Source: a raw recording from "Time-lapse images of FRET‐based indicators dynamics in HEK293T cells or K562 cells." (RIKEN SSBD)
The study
Clustered protocadherins are cell-surface adhesion proteins involved in neuronal self-recognition. The collection tests FRET indicators of protocadherin binding between cells, comparing original with optimized linkers and matched with mismatched protocadherin pairs. Donor and acceptor cells were transfected separately, mixed, and imaged live 24 h later on an Olympus FV1000 confocal.

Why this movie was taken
It is one of several recordings of the matched pair with original (pre-optimization) linkers. One HEK293T population expresses mouse γB2 with mTurquoise2 in EC1 (donor), the other γB2 with Venus in EC5 (acceptor); both lack the intracellular domain. Top, cyan: donor, 405 nm excitation. Bottom, yellow: acceptor excited directly at 515 nm, not a FRET channel. Both show the same 27.6 x 7.2 µm field in one plane (60x), with 60 frames about 1.06 s apart, 0 to 62.5 s. Between frames 10 (9.5 s) and 11 (10.7 s), a brief full-power 515 nm pulse was aimed at an undrawn 2.8 µm circle, centred about 59% from the left and 56% from the top of each panel, to bleach Venus. In this assay donor brightening there would indicate FRET. Images are lightly smoothed and enlarged 3x (0.046 µm per pixel), with fixed contrast per channel and no drift or fading correction; the brightest donor pixels saturate. Temperature is unknown.

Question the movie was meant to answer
Does donor or acceptor signal at the contact change after the pulse, and if so where, when and in which direction?

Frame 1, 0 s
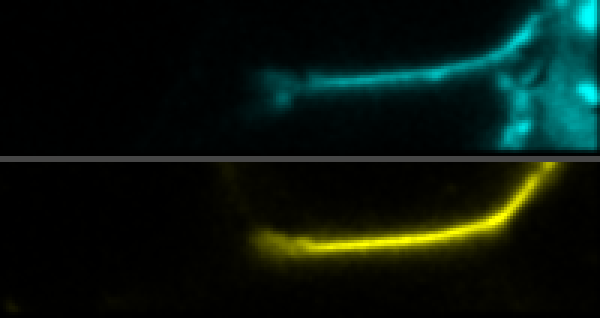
Two HEK293T cells, each making one half of a binding sensor, have met and gathered γB2 protocadherin at their contact. Structural work on clustered protocadherins shows that matched molecules on facing membranes bind head to tail through EC1–EC4, while cis contacts near the membrane help link these pairs into zipper-like arrays. That antiparallel arrangement should bring mTurquoise2 in EC1 of one cell near Venus in EC5 of the other, close enough for energy transfer if the linkers and orientation allow. Without the intracellular domain, the contact reports mainly extracellular adhesion.

Both proteins trace the same narrow, curved seam, as expected if trans binding traps them there, though overlap at this resolution cannot prove binding or FRET. Venus is far weaker on the acceptor cell's non-contact membrane, just visible leaving one end of the seam, which supports enrichment at the contact. At that end both signals broaden and fade, probably where the membranes tilt or ruffle. The donor cell also holds much mTurquoise2 protein in its body, with bright spots, probably secretory or endosomal pools that cannot pair with the neighbour.

This is the unbleached baseline. Destroying Venus in part of the seam should brighten the donor there if Venus was quenching it, and any Venus recovery will report exchange.

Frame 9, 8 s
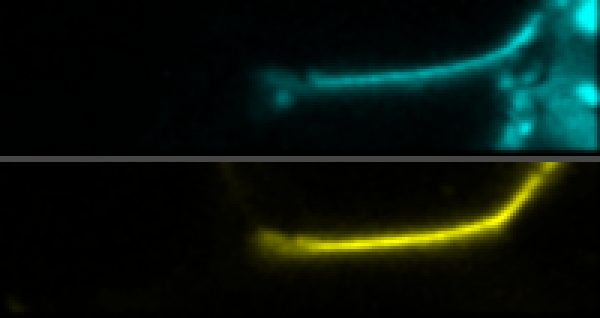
The adhesive seam holds steady through the baseline: both proteins keep the same curved track with little displacement, as expected if trans-bound γB2 fastens the two membranes together. mTurquoise2 along the straight stretch varies by only about 1%, while Venus dims by about 4–5% along the whole seam, which fits gradual bleaching by imaging better than loss of protein from one place. Neither trace can show whether individual molecules are staying put or exchanging, since balanced exchange would look the same.

The membranes around it are livelier. At the seam's loose end, the donor's small round spot brightens for a few seconds and settles again while the Venus edge reshapes slightly, probably small ruffles or folds moving through the focal plane. A small mTurquoise2 bright spot partway along the seam fades over the first few seconds without a matching Venus change, so it is more likely a donor-side vesicle or fold leaving focus than a change in energy transfer. Inside the donor cell, spots near its margin shift and separate modestly, consistent with membrane or vesicle movement.

Local donor changes can therefore occur without bleaching; a FRET response should instead coincide with the pulse and with Venus loss at its target.

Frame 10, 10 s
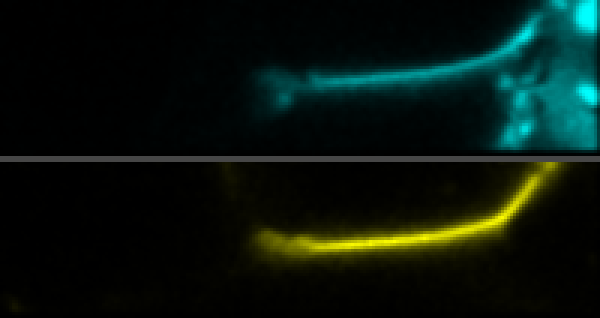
The contact is still in its resting state: this is the last frame before the pulse, and Venus runs unbroken through the straight stretch of seam about to be targeted. Neither protein shows a lasting gain or loss there, so the adhesive array enters the bleach with its position and γB2 content essentially unchanged. Over these seconds, any turnover of γB2 must be nearly balanced or too slow to see.

Only the less constrained membrane stirs. At the seam's loose end, the Venus edge gathers into a slightly different fold and the donor patch loses some definition, probably from continued ruffling or a small tilt through the focal plane. The donor cell's internal mTurquoise2 spots keep nearly the same arrangement, so no new delivery to the contact is evident.

The steady baseline neither supports nor excludes FRET; that depends on how the donor responds when Venus is destroyed.

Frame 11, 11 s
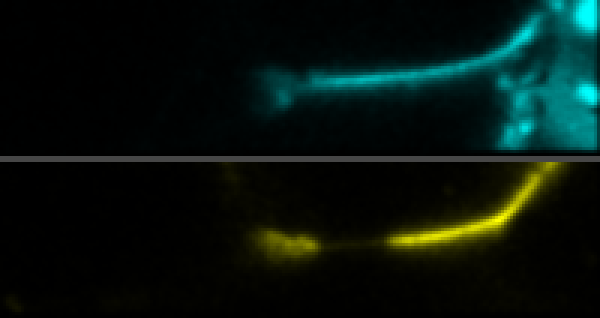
The pulse has destroyed most Venus fluorescence in the targeted part of the adhesive seam, and the donor facing it brightens at once: this is the FRET response. Venus falls by almost 90% over about 3.5 µm, a little wider than the aimed circle, while mTurquoise2 along the same stretch rises by about 18%, against a baseline flicker of about 1%. The rise fades out where unbleached Venus begins, and the rest of the seam hardly changes. mTurquoise2 was therefore being quenched by Venus on the facing cell, an apparent transfer efficiency of roughly 15% averaged over bound and unbound donors. For mTurquoise2 and a close relative of Venus, half-transfer lies near 6 nm (PMC5607329), so many γB2 pairs probably hold their tags within several nanometres.

Strong yellow light can itself brighten other cyan proteins by 10–15% or turn some yellow protein cyan (PMC3072413). Those effects could contribute, and this movie has no mismatched pair to exclude them.

The contact itself stays intact, since mTurquoise2 still runs unbroken along the track. The acceptor protein is almost certainly still there but dark, as γB2 could hardly leave so cleanly within a second. Venus just outside loses about a tenth, probably from stray bleaching light.

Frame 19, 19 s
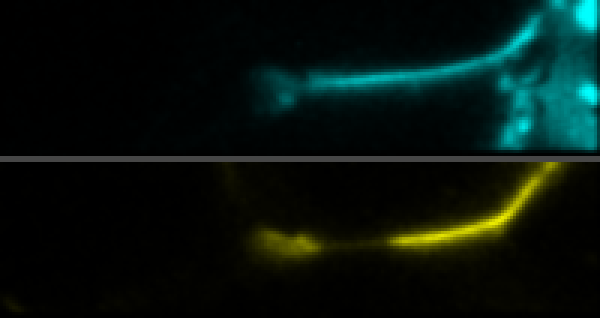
The γB2 molecules are staying put: more than eight seconds after the pulse, the bleached stretch of seam remains a dark gap with nearly the same ends, and unbleached Venus has not flowed in from either side. A membrane protein diffusing freely at typical rates, a few tenths of a square micrometre per second, would already have blurred and partly filled a gap this size. Most acceptor γB2 is therefore probably held by its trans partners and cis neighbours, although slow diffusion from crowding could contribute.

The residual Venus thread recovers slightly, from about 11% to 13–15% of its starting brightness, mostly within the first few seconds. A minor mobile fraction creeping in could explain this, as could Venus molecules returning from a reversible dark state.

mTurquoise2 along the gap stays about 17–18% above its baseline, neither climbing further nor falling back. The unquenching was thus complete at the pulse and has lasted, as expected if no bright acceptor has replaced the dark one. The donor cell's internal spots also hold their arrangement, with no visible delivery to the seam.

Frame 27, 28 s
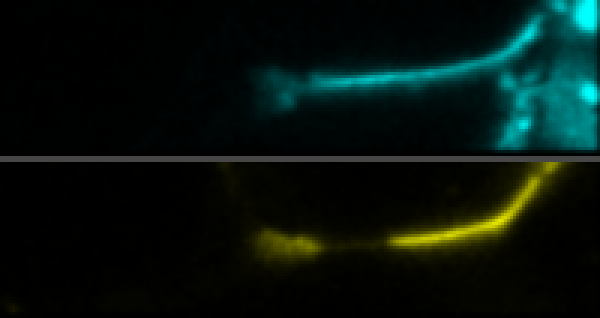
The acceptor γB2 array remains locked in place: about 17 s after the pulse, the bleached gap has nearly the same ends, and unbleached Venus still stops abruptly at both. Edges this sharp suggest that most molecules diffuse at no more than about 0.01 µm² per second, far slower than a typical free membrane protein. Trans and cis binding probably hold them, although crowding may help.

The residual Venus thread has reached a plateau: allowing for the general fading, it keeps the small gain made in the first seconds but adds nothing. A quick rise that then stops fits a brief dark-state return or a very small mobile pool better than steady exchange.

mTurquoise2 along the gap is still about 18–19% above its resting level, while the seam beyond the gap stays near baseline. The donor therefore remains unquenched opposite dark Venus. Donor γB2 remains at the contact, but its exchange is untested because only Venus was bleached.

At the seam's loose end, the membranes still shift, and the small donor spot becomes slightly less distinct, probably through ruffling or a change of focus.

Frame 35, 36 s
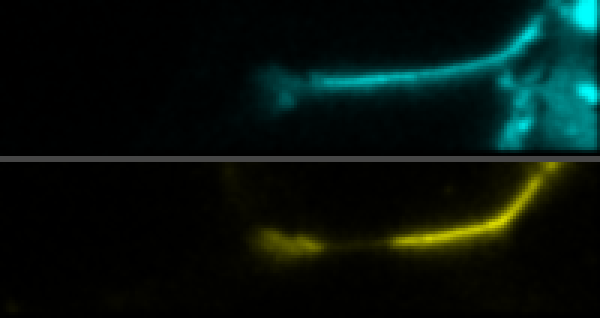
The acceptor γB2 array still has not mixed: about 26 s after the pulse, the dark stretch keeps almost its original length. The Venus edge nearest the loose end becomes more tapered, but both edges are displaced by about 0.1 µm the same way rather than closing in. This is probably the seam itself being reshaped, not molecules diffusing into the gap; the donor cell's compartments have barely moved, so drift of the field explains little of it. The residual thread shows no rise beyond flicker. Each additional second without filling favours γB2 held by its binding partners over a slowly diffusing pool.

Unbleached Venus has lost about a fifth of its starting brightness along the seam, even far from the gap, which fits stray light from the pulse and gradual bleaching by repeated imaging better than loss into the gap. Allowing for that fading, the thread is still flat.

mTurquoise2 through the gap stays close to a fifth above its resting level, a lasting, localized unquenching that still matches the stretch of lost Venus. Within the donor cell, a bright compartment becomes more elongated and a dark cleft near the margin opens slightly, probably reflecting membrane or organelle movement away from the contact.

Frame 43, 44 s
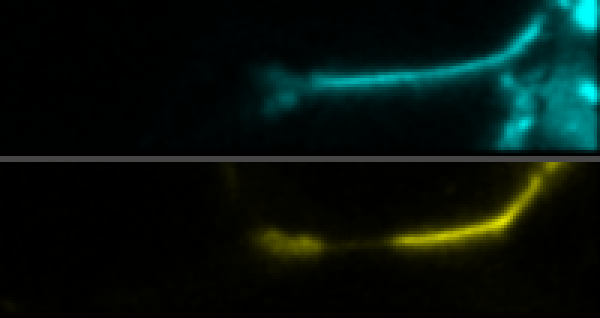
The acceptor γB2 array is still holding its bleach pattern. About 33 s after the pulse, the dark stretch has nearly the same length, and its residual Venus thread has not risen above flicker. With so little blurring for so long, the mobility limit tightens to at most a few thousandths of a µm² per second for most molecules, which favours binding within the array over crowding alone.

The Venus edge that tapered toward the gap by 36 s has become blunter again. Reversible change of this kind supports membrane reshaping at the loose end rather than γB2 creeping inward. The donor's small spot there stays about as bright but sends out a short side arm, probably as a ruffle tilts or enters the focal plane.

mTurquoise2 through the gap remains about 20% above its resting level, while the seam farther along stays within a few percent of its own. The donor is thus still locally unquenched, as it should be while its partners' Venus stays dark. Venus far from the gap is now about a quarter below its start, consistent with imaging fading. The donor cell's internal compartments shift only subtly.

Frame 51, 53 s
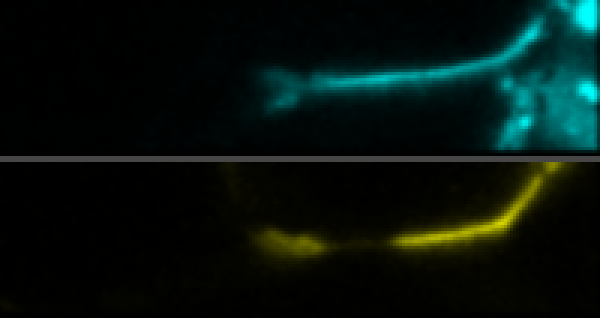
The acceptor γB2 array keeps its bleach pattern: about 43 s after the pulse, the dark stretch has the same length, and its Venus thread is no brighter. Both ends have by now slid together by about 0.2–0.3 µm toward the donor cell body, so the pattern is being carried along with the seam rather than filled in. With unbleached molecules directly at both ends, lack of supply cannot explain the missing recovery, so most acceptor γB2 in the seam is effectively immobile on this timescale, probably held by trans and cis binding.

mTurquoise2 through the gap is still about 15–17% above its resting level, with no slow additional unquenching. Such persistence fits donors whose bound partners stay the same, dark molecules, since arriving bright Venus would quench them again.

The clearest change in shape is at the loose end, where the donor patch sharpens into two short arms and the overlapping Venus patch loses its lobed outline and becomes smoother. Both membranes are probably reshaping or tilting together there, while the tightly apposed seam changes less. Spots near the donor cell's margin only flicker in sharpness, with no visible transport to the contact.

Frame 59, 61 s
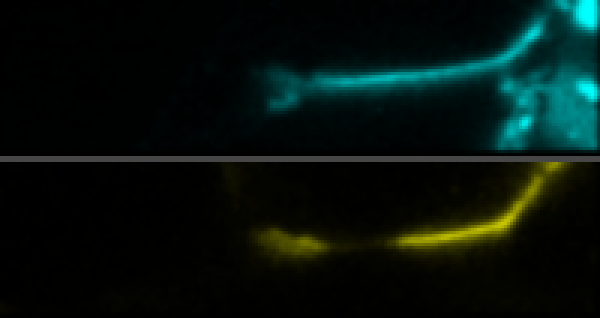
The acceptor γB2 array ends the recording essentially as the pulse left it. About 50 s after bleaching, the dark stretch still separates two bright segments and its residual Venus thread is no stronger, so there has been no visible refilling by lateral movement or delivery of fresh protein. Most γB2 here is therefore immobile over a minute, probably held by trans and cis binding. Without a mismatched or non-contact bleach, crowding cannot be fully excluded.

mTurquoise2 through the gap is still about 15% above its resting level, in the same stretch as the missing Venus. Acceptor loss was immediate, local and lasting, and the donor's rise was too, which is what energy transfer across bound pairs predicts. Even with the original linkers, these sensors therefore report binding with a modest signal, although light-driven brightening of the cyan protein could account for part of it.

At the loose end, the donor's lower arm brightens and bends into a clear hook, and the Venus patch regains an uneven outline, supporting continued ruffling rather than γB2 spreading along the seam.

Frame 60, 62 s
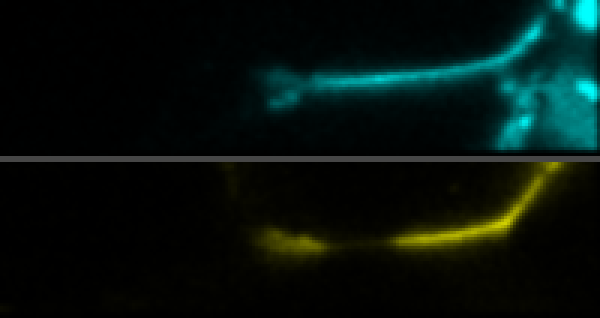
The γB2 contact does not visibly change over this last second. The acceptor array keeps its dark stretch between the same two bright Venus segments, about 52 s after the pulse, and the slight differences at the gap's ends and in its residual thread are no larger than flicker. Most acceptor γB2 therefore remains effectively immobile to the end, probably held by trans and cis binding.

mTurquoise2 still crosses the gap at about 15–18% above its level before the pulse, so the donor response has lasted as long as the acceptor loss. That points to energy transfer between bound partners before the bleach, modest in size, and to adhesion that survived it.

Inside the donor cell, a small faint spot fades and the spots near the margin soften slightly, probably as vesicles or membrane shift through the focal plane; none visibly moves to the seam.

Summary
Matched γB2 protocadherins from two HEK293T cells gather in a narrow adhesive seam. In other work, such molecules bind head to tail across facing membranes and link in cis into zipper-like arrays (PMC8901172); this movie shows the enrichment and a donor response that fits such binding, but not the molecular arrangement.

From 0 to 9.5 s the seam held its track while Venus faded by about 5% and membrane at the loose end reshaped. By 10.7 s the pulse had darkened Venus by almost 90% over about 3.5 µm, and mTurquoise2 in that same stretch rose by about 18% without any break in the seam, so the contact survived and its donor was unquenched. For the next 52 s the dark stretch kept nearly its full length and did not refill beyond a gain of a few percent in the first seconds, and the donor stayed about 15–20% up. Most acceptor γB2 there is therefore effectively immobile over a minute, probably held by trans and cis binding, although crowding may contribute. Outside the gap Venus also lost about a third by the end, from stray pulse light and imaging.

The loose end kept reshaping, and compartments in the donor cell shifted subtly without visible delivery to the seam.

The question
Yes, both signals change, in opposite directions and in the same place. Venus falls sharply in the targeted straight stretch between frames 10 and 11 (9.5 and 10.7 s), and the loss persists to 62.5 s. mTurquoise2 rises there in the same interval by about 18%, against a baseline flicker of about 1%, with no delayed increase and no clear return to baseline. Seam well outside the gap stays within a few percent of its donor baseline.

The result supports FRET across the contact, with an apparent efficiency of roughly 15% averaged over all donors. Other recordings of the same pair agree: three more with the original linkers rise by about 15–24%, and two with optimized linkers by about 22–24%, too few to rank the linkers. What this movie cannot exclude is that part of the rise comes from the light itself, since strong yellow light brightened other cyan proteins by 10–15% and can convert some yellow protein (PMC3072413). A mismatched pair or donor-only contact given the same pulse would settle that.

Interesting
First, acceptor γB2 lacks its intracellular domain yet hardly exchanges, so direct cytoplasmic anchoring through that domain is unnecessary for this immobility. A relative, γB4, forms ordered zigzag arrays between HEK293 cells only when the whole domain is present-free, that is, deleted (PMC11830823), so the deletion may even favour a rigid array. I am confident of the slow exchange, less so of its cause. Bleaching non-contact membrane, mismatched pairs and cis- or trans-binding mutants would separate binding from crowding.

Second, both gap edges slide about 0.3 µm toward the donor cell body while the gap keeps its length, and the seam near its bend shifts by a similar amount toward the donor side. Most of the donor's internal compartments move far less, so stage drift is unlikely to explain it. The array may shift or bend as a connected unit under cell tension; confidence in the movement is good, in its cause low. Bleaching several stripes and inhibiting actomyosin would test it.

Third, the loose end changes shape repeatedly while the seam beside it keeps its form. Ruffling membrane may mark where adhesion gives way, or where it could extend. The reshaping is fairly certain, but its role is a guess. Longer z-stacks with a membrane dye, plus bleaching Venus at this end, would show whether γB2 exchanges or joins the seam there.

